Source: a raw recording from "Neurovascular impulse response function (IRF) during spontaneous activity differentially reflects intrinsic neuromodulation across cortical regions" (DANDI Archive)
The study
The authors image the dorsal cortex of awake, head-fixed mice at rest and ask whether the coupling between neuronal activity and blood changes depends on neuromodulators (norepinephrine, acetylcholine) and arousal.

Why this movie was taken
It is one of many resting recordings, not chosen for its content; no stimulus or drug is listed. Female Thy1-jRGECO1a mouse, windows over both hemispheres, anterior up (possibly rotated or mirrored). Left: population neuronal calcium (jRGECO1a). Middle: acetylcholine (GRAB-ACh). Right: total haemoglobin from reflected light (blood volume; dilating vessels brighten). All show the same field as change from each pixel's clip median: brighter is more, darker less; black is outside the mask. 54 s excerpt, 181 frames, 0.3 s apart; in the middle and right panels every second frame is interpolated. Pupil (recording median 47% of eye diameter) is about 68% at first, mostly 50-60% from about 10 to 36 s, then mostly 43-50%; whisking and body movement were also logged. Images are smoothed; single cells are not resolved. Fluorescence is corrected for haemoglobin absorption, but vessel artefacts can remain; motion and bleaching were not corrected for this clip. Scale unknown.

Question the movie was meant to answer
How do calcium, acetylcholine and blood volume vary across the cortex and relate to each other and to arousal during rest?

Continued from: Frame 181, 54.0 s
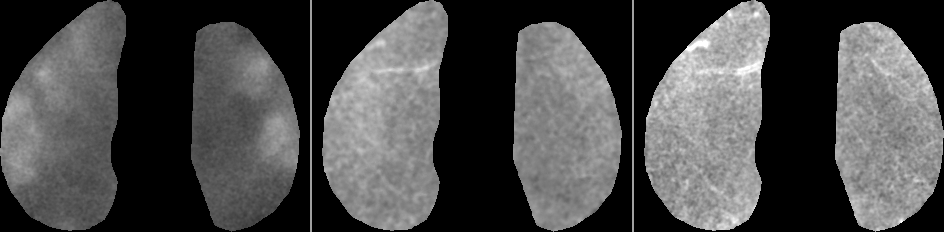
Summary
In this cortex, excitatory firing, cholinergic input and vessel volume are linked but keep different maps and timing. Firing repeatedly rises over central cortex in both hemispheres (3.3, 4.5, 17.4, 20.7, 28.8, 47.4 s, with weaker bursts between), collapses, and on average lateral cortex peaks 0.6-0.9 s later. Acetylcholine usually rises across the whole cortex around the central phase, then falls without following the lateral foci. Both follow logged whisking closely (r about 0.7 over 2 s bins), but not body movement.

Blood volume combines two patterns. Central cortex becomes fuller than lateral cortex about a second after central firing, while anterior and lateral tissue empties 2-2.5 s after it. While the pupil is wide at 0 s, medial vessels are full and anterior and lateral tissue is low. At 45.0 s, with a narrow pupil, little whisking and low acetylcholine, central tissue is low and lateral tissue full, although lateral cortex shows only brief flashes of firing.

Local dilation within a broader constriction would explain these maps, and a similar centre-surround arrangement has been described for blood flow [PMC12516802]. Norepinephrine is a plausible constrictor but was not measured, and motion and residual haemoglobin artefact affect the fastest changes.

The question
The movie answers partly. Calcium is the most regional and fastest signal, acetylcholine the most global. Coupling looks inconsistent in single bursts because global swings mask it, but the central-minus-lateral difference in blood volume follows central calcium throughout (r 0.76 at 1.2 s), most clearly at 29.4 and 47.4-48.6 s. Other filling is not local: vessels begin refilling by 24.0 s before central firing returns, and lateral tissue stays full over silent cortex at 45.0 s.

Acetylcholine and haemoglobin often rise together, but the sensor map carries vessel artefact, and removing a vessel-sized share of haemoglobin abolishes most of their match while its tie to central calcium remains. They separate at 33-35 and 42-45 s. Acetylcholine peaks at 28.2 s, not with the widest pupil at 0 s, and is high again at 37.2 s, so it tracks brief whisking bouts better than pupil size. In other work cholinergic and noradrenergic axons also follow whisking bouts across dorsal cortex [PMC10238096]. One clip, without norepinephrine, cannot establish cause.

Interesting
1. Central bursts and acetylcholine rise with whisking. The same holds in another clip of this mouse and in three other mice with the acetylcholine sensor, so I am confident of the association, less of what drives it. Aligning calcium to whisking at full frame rate, then silencing facial motor output or thalamic input, would separate motor command, sensory return and arousal.

2. Lateral cortex often alternates between hemispheres within 0.3 s (12.0, 33.3, 44.7 s) while central cortex stays matched. In two events, one in each hemisphere (22.5, 54.0 s), activity or silence moves inward, but this is not consistent across the clip. My confidence in travel is low, because samples 0.3 s apart can miss faster rhythms. Faster imaging would test it.

3. Anterior and lateral vessels empty after central bursts and refill later. This could be noradrenergic constriction released with whisking bouts. The pattern is strong here but weaker in another clip of this mouse and inconsistent in other mice, so my confidence is low to moderate. Imaging norepinephrine with motion-corrected arteriole diameter, with and without adrenergic blockade, would help. An acetylcholine-insensitive GRAB control is needed for the sensor artefact.

